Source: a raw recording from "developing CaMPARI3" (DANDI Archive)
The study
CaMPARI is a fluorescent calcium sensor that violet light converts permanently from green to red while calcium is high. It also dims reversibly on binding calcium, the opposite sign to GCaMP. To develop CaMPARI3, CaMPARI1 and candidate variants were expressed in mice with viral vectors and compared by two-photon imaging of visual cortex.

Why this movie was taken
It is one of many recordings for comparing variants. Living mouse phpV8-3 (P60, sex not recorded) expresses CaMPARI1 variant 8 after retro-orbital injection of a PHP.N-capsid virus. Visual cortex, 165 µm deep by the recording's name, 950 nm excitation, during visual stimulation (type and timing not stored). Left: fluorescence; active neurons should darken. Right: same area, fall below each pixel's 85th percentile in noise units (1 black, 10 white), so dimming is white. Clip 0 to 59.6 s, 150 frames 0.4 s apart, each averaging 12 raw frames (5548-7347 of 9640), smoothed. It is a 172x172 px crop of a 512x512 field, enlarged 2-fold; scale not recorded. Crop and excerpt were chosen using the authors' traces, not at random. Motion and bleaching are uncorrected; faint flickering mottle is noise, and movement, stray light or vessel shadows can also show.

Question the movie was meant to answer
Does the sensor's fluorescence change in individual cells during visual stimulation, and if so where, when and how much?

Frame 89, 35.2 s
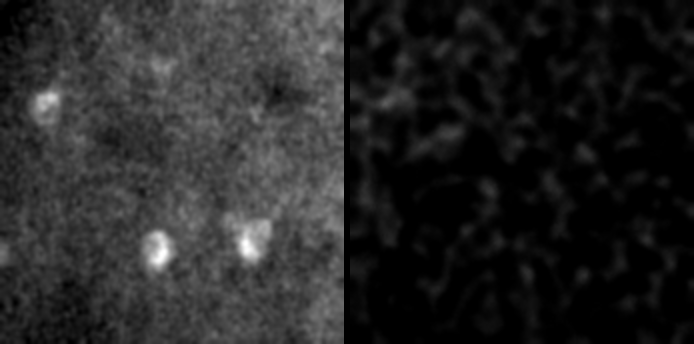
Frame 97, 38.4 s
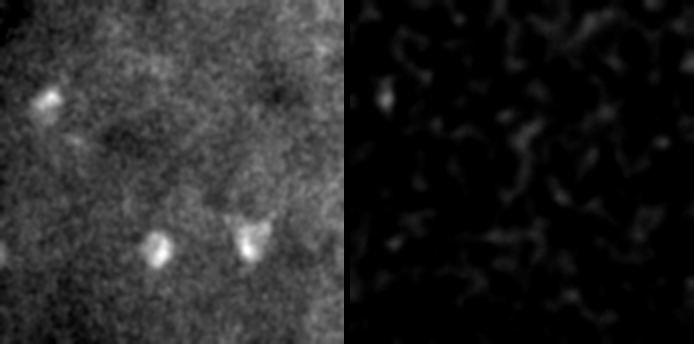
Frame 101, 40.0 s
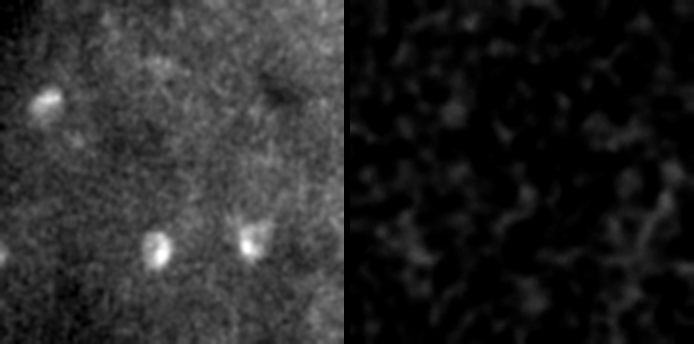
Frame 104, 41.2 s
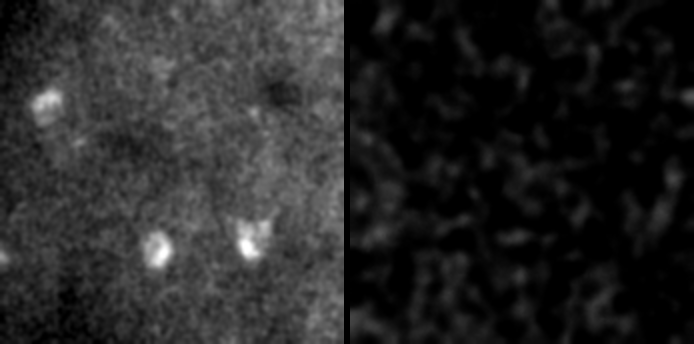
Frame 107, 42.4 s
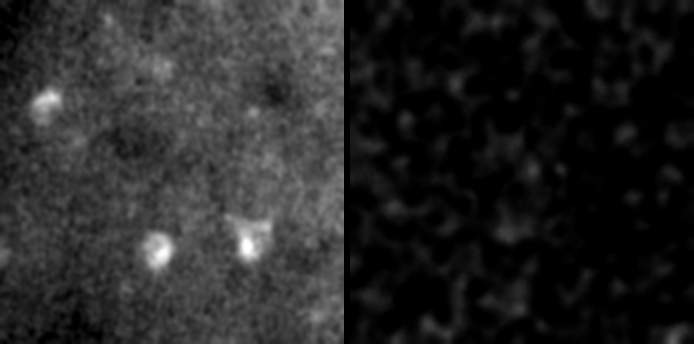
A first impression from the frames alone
Deepest single-cell dimming: the soma loses about a fifth of its brightness and regains it. This is the strongest soma-confined patch in the dimming map, near 37.2 s. By the notes' measurements the soma is about 20% below its usual brightness above neuropil at 36.4 to 36.8 s, upper half about 28% and lower half about 18%. A calcium rise with spiking should dim CaMPARI throughout the cytoplasm, so loss in both halves fits a response. The fall is uneven, though, a small structure beside the cell dims with it, and a wider area around the soma darkens, so a tilting or sinking section remains possible.

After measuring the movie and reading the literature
One brain cell briefly dims; cause not settled
One cell in a living mouse's visual cortex lost about a fifth of its glow for roughly two seconds and recovered, more than noise would give, but its shape changed as it recovered, so tissue movement is as likely as a calcium response.

The tests that would decide the cause could not be run: repeats of the stimulus, a z-stack, a calcium-insensitive label and the raw 30 Hz frames are not available. The shape test that could be run came out against simple calcium dimming.

CaMPARI darkens when calcium rises, so a firing neuron should dim across its soma and recover. The isolated cell, 1 of 3 bright somata, dims once. Registered and neuropil-subtracted, it sags to -9%, reaches -18.6% at 36.8 s and is within 3% by 38.0 s; its cap loses 22%. Lateral movement is at most a quarter of a pixel, and the background is steady during the trough. Noise scaled to the cell's brightness reached that depth in 0 of 1,108 positions. The dip is therefore probably real, although the excerpt was chosen to contain one.

The first reader's details hold less well. The lower soma falls about 10%, not 18%, and falls further at other times. The process above dims faintly and the spot below hardly. The surroundings darken only 1.1-1.5%, slightly beforehand.

Three measurements count against calcium alone. The right of the cap overshoots while the left is still dark, the largest such difference in the clip; a uniform dip injected into matched noise produced it in 0 of 4,432 trials. Soma B makes its own deepest dip two frames later, and A and B covary in the second half of the clip (r 0.60) but not the first. And this cell brightens too, by up to 20% in the first frame. Against movement, soma C and the vessel profiles show no matching change.

Across five movies, 5 of 17 structures dip to z -3.6 or below and none rises as far, so real dimming exists in this dataset. The clearest is in rec_15979217, a loss of nearly half, similar in bright and dim parts. Several of the dips coincide with dips in neighbouring structures. The same mouse's other recording shows none.

I give calcium and local tilt about 42% each, selected noise 10% and blood-related shading 6%. Averaging and smoothing cannot create a 2 s dip but could hide brief tissue jumps. If it is calcium it is ordinary: single V1 neurons dim at 950 nm during gratings with CaMPARI1, median -10.5% (PMC9871923, opened in passages). Nothing is left as new except an unreplicated instance in variant 8. No CaMPARI3 paper was found.

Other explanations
1) Axial or tilting movement, about 42%. For: uneven recovery (0 of 4,432 by uniform dimming), cap-weighting, tiltX z 4.2 at frame 96, process dims (z -2.8), soma B's later dip and A-B r 0.60 in frames 100-146, two-sided fluctuations in this cell. Against: lateral shift <=0.25 px, soma C flat, vessel profiles show no matching change, A-B r about 0 before frame 82, and somata are expected to change relatively little for a few microns of z displacement (PMC7318612).
2) Photon noise plus selection, about 10%. For: dip-selected excerpt, z -3.6, bright-pixel variance 2.4x the background. Against: 0 of 1,108 scaled positions reach the depth.
3) Vessel or haemodynamic shading, about 6%. For: ring darkens 1.1-1.5% first. Against: 4-5 raw units against 21-25 in the soma; soma-shaped loss.
4) Bleaching, saturation, repeated frames, lateral drift: excluded as main cause.
Processing: averaging 12 raw frames and 0.4 s smoothing cannot make a 2 s dip in one soma, but can hide brief jumps of the tissue and blur onset and recovery; a crop of a single plane cannot show z movement; and the excerpt was chosen for a dip.

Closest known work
Nearest, opened in passages: PMC9871923, CaMPARI1 vs CaMPARI2 in mouse V1, 950 nm, 30 frames/s, 512x512, gratings 4 s with 4 or 8 s grey, lightly anesthetized. Same: fluorescence decreases of single V1 neurons during visual stimulation; median response -0.105 for CaMPARI1; the Fig. 4A caption says it shows example traces. Differs: known stimulus times, motion registration, locally injected AAV, not variant 8. What is left as new: nothing beyond one unreplicated instance in another variant.
PMC6202339 (opened in passages): CaMPARI2; describes CaMPARI1's calcium unbinding as slow; differs in sensor.
PMC7318612 (opened in passages): z-motion creates apparent activity, less so in somata; differs in sensor and compartment.
PMC10570384 (opened in passages): snapshot photoconversion in freely moving mice; matched passages contain nothing on this.
PMC12119086 (title and opening only): haemodynamic occlusion in two-photon GFP recordings.

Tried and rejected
Registration as explanation (no effect). Bleaching (dip recovers). Template-plus-gradient fit: gain falls to 0.75-0.80 with normal residual in the trough, but residual and tilt rise at frames 95-97, so the trough alone fits dimming and the recovery does not. Vessel and edge traces: no matching change. Whole-clip A-B correlation 0.32 first taken as unimportant; splitting it showed it sits in the second half, and I lowered the calcium probability from 50 to 42%. First registration attempt failed on a library argument. Blob detection found nothing in rec_15980017 because its image is lost. The dim cell in rec_15978672 is hard to see by eye.

